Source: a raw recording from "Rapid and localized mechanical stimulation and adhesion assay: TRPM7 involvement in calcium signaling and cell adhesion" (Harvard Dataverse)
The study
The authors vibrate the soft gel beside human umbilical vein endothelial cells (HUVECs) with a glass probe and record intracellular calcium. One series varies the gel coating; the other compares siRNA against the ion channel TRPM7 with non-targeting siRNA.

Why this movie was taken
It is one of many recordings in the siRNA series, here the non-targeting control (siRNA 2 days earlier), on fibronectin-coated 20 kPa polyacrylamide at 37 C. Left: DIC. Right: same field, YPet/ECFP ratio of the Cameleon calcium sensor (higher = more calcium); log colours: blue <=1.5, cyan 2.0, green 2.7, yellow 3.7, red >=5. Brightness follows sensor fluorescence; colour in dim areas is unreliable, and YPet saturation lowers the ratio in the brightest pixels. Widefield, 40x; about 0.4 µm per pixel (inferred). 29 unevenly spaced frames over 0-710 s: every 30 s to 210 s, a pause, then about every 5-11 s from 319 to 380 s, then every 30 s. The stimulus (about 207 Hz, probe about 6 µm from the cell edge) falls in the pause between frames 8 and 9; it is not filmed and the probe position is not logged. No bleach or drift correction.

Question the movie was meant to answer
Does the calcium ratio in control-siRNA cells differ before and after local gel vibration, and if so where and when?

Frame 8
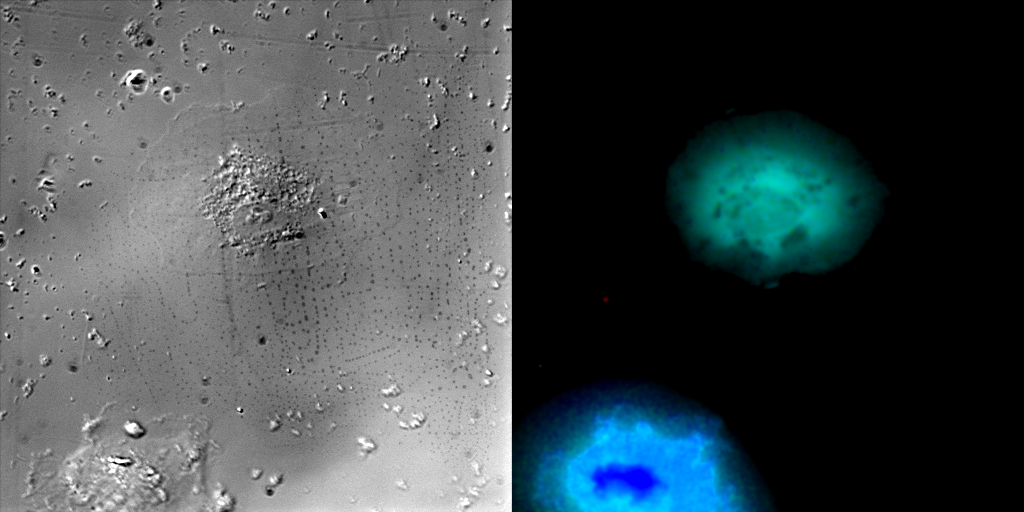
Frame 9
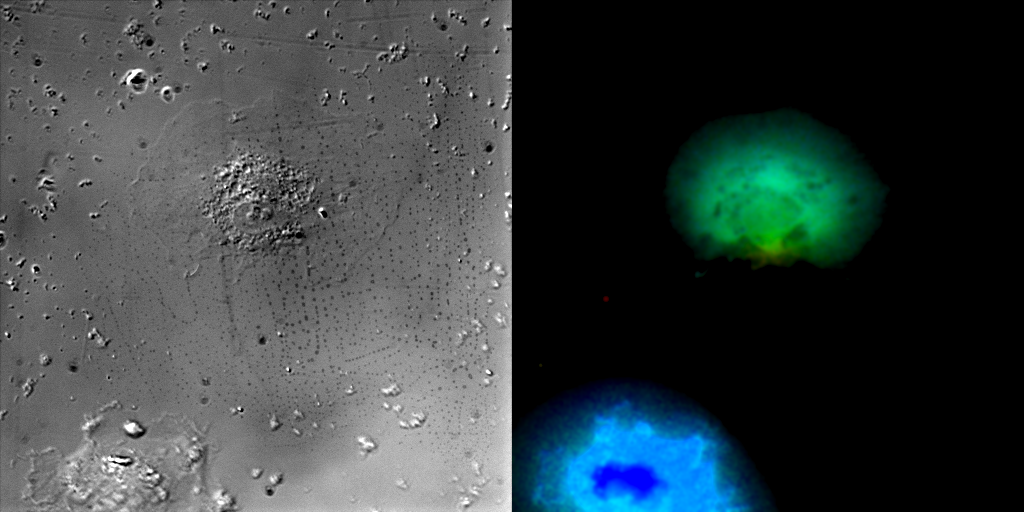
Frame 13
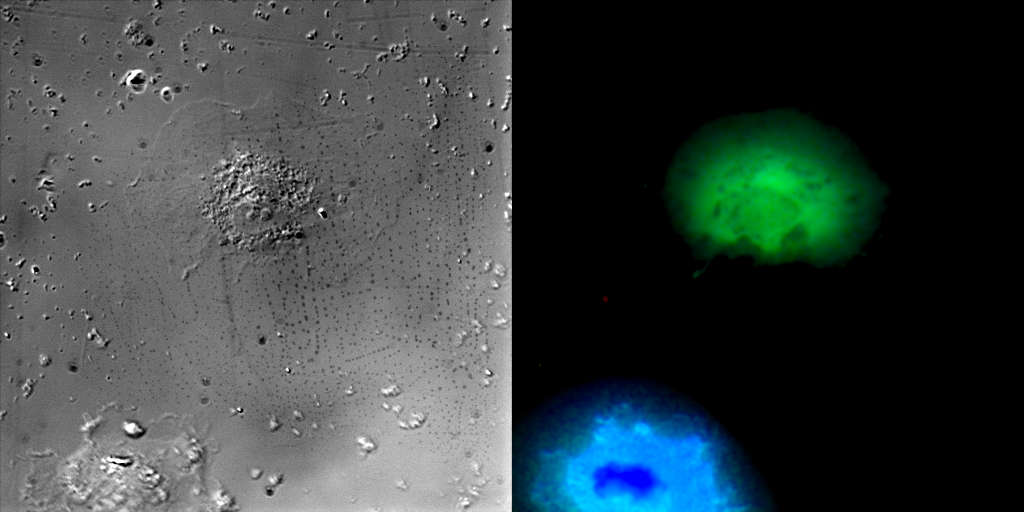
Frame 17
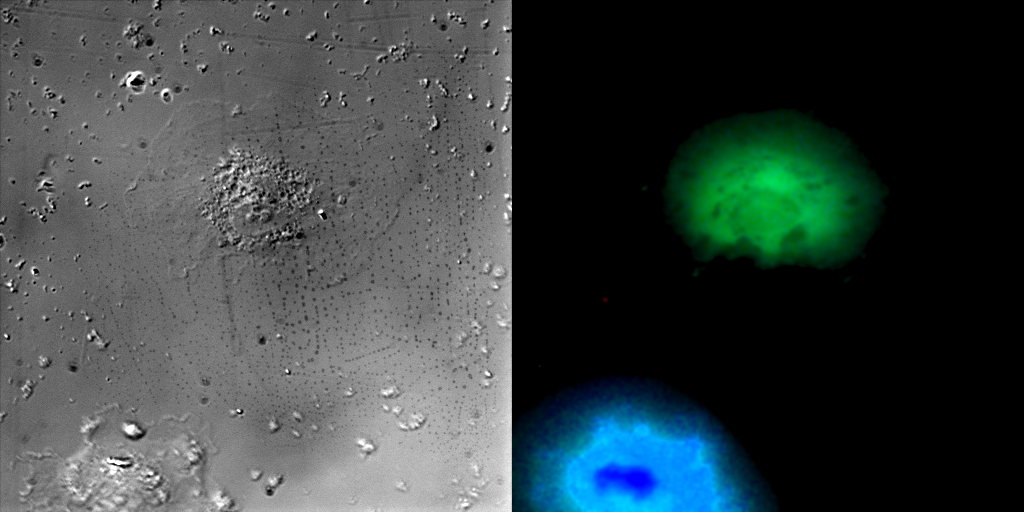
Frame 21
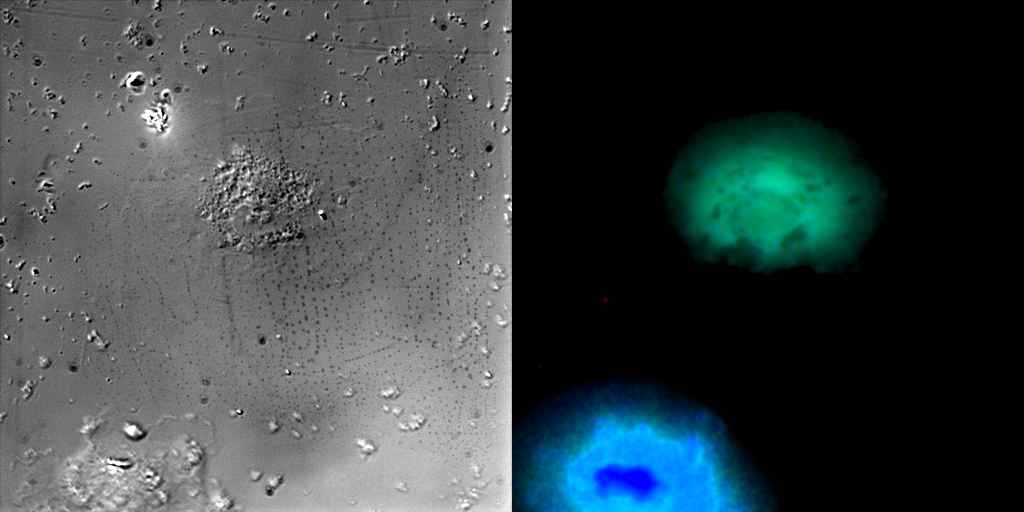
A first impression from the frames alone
The perinuclear organelles seem to draw together across the stimulus and relax as calcium clears. Seen by eye in DIC: from frame 8 to frames 9-13 the granule cluster looks more compact. Its far border lies closer to the nucleus, then moves back out by about frames 20-21, while fixed gel marks stay in place and the sensor's far margin holds. The shift is small and unmeasured, and the shading changes across the same pause. Inference: calcium-activated myosin may have contracted the cell interior as a whole, so the local margin retraction would be only the part where adhesion gave way. The earlier notes treat retraction as one-sided. TRPM7's reported link to myosin II would make this worth comparing in the knockdown.

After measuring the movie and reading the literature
Cell contents shift away from one side
In 2 of 6 blood-vessel cells examined, granules next to one cell edge had shifted inward by a fraction of a micrometre after the gel beside the cell was vibrated, while those on the far side moved much less; why they moved is not known.

What is missing comes first. The shift happened in an unfilmed 109-s gap, the probe was not located, margin retraction was measured in one cell only, and nothing here perturbs myosin. Cause is therefore untested.

What is seen: granules near the margin where calcium rises first move inward between frames 8 and 9, by 1.8 px (about 0.7 um) in the lowest rows, against about 0.5 px in the upper rows. Equal gaps before the stimulus give at most 0.2 px in those lowest rows. The cluster is about 1-1.5% shorter along this axis and not measurably across it, so the first reader's "more compact" is partly right. Yet pre-stimulus drift already shortens it by 0.4-0.6% per equal gap, and textured area cannot decide at this size. The shift is uneven: the lower right scarcely moves. The method recovers imposed compressions of 0.5-3%.

The impression that the far border closes in comes from two defocused-looking lobes at upper left. The rest of that border stays within 1 px. The lobes lie 4-12 px farther in at frame 9, depending on the measure, and return by 349-369 s on most measures and 410 s on one, while far-side calcium is near its maximum until 369 s. They then drift farther outward as calcium falls. Their height may have changed.

Recovery is mixed. Lower-left granules stay 2.2 px displaced after calcium has recovered; central ones recover about half while it falls. This does not exclude a calcium-triggered contraction with slow recovery.

The one-sided gradient occurs in 2 of 6 cells: here and in NONTARG-D1-C4 (1.5 px near, 0.1 px far). One further control is weak; a control with a clear calcium rise shows none; neither TRPM7-siRNA cell shows it. Group comparison is not possible.

Could processing have made it? The dark dots belong to the camera or optics, recurring in all six movies, and would mislead anyone using them as gel marks. Removing them by temporal median could smear the step, but unseparated data agree in sign and approximate size. Debris sharpness argues against refocusing at the gel plane. DIC is a single plane, so vertical movement is not resolved.

My reading (about 55%) is that one margin's retraction drags nearby organelles. Against it, the margin re-advances by 380-410 s while those granules stay displaced. Whole-interior contraction keeps about 20%. The nearest paper opened, PMC2675060, reports traction changes after local gel indentation. Organelles moving with a retracting edge is ordinary mechanics (established knowledge); what is left is a small displacement map and a warning about the dots.

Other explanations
(1) Calcium-activated contraction of the whole interior (first reader), about 20%: for - shortening present while calcium is high, central granules recover about half as calcium falls, strain-ratio r = -0.70 over all frames, lobe-ratio r = 0.75 after the stimulus, and in NONTARG-D1-C4 shortening accompanies a calcium rise; against - one axis only, upper granules do not move inward, lobe back at baseline (2 of 3 measures) while far ratio is 2.45-2.47, lower-left granules and NONTARG-D1-C4 do not recover with calcium, no shortening in NONTARG-D1-C2 despite a calcium rise. A calcium-triggered contraction with slow or plastic recovery, anchored at the far side, is NOT excluded. (2) Lasting gel deformation or probe contact, about 15%: a step with partial permanence fits; rod-like debris at right moved 0.05 px vertically, 0.45 horizontally, but little debris lies at the near margin. (3) Spontaneous drift or registration artefact, about 10%: strain drift before the stimulus is substantial, but the near-side step is about 10x equal-gap controls. For the lobes, a change of height rather than position is about 30%.

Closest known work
Nearest, opened in passages: PMC2675060 - indenting a gel with a microneedle causes prompt traction loss judged not calcium mediated, then recovery with calcium-dependent reinforcement; comparable results stated for HUVEC without data. Same: transient local gel deformation under an adherent cell. Different: traction in smooth muscle, no organelle map. PMC3203865 (opened in passages): earlier gel vibration of HUVEC by the same group; ML-7 and cytochalasin D reduce global calcium responses; no shape change in the passages found. PMC5140269 (opened in passages): calcium-driven actin reset freezes organelles, reversing in minutes; immobilisation, not directed shift. PMC4422584 (source, opened in part). Left as new: only an organelle displacement map in 2 cells, of an ordinary kind. Searches for margin detachment moving organelles were few.

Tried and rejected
Whole-patch phase correlation mixed the fixed dots with moving features; layers were then separated. Separation uses a median over neighbouring frames that spans the pause, but unseparated data give the same sign (-0.63 px, -8.6e-3 at frame 9), and the repeat was measured unseparated. Late strain depends on method: about -1 to -5e-3 at frames 23-25 in a check, -7 to -10e-3; so recovery of strain is not firmly measured. Frame 27 gives a false -17e-3 with 2.6 px stage drift. Strain-ratio and lobe-ratio correlations are confounded by drift and shared decay. Cluster area lacks the power to decide and is withdrawn as evidence against compaction. My earlier statement that no component keeps time with calcium was too strong and is withdrawn.

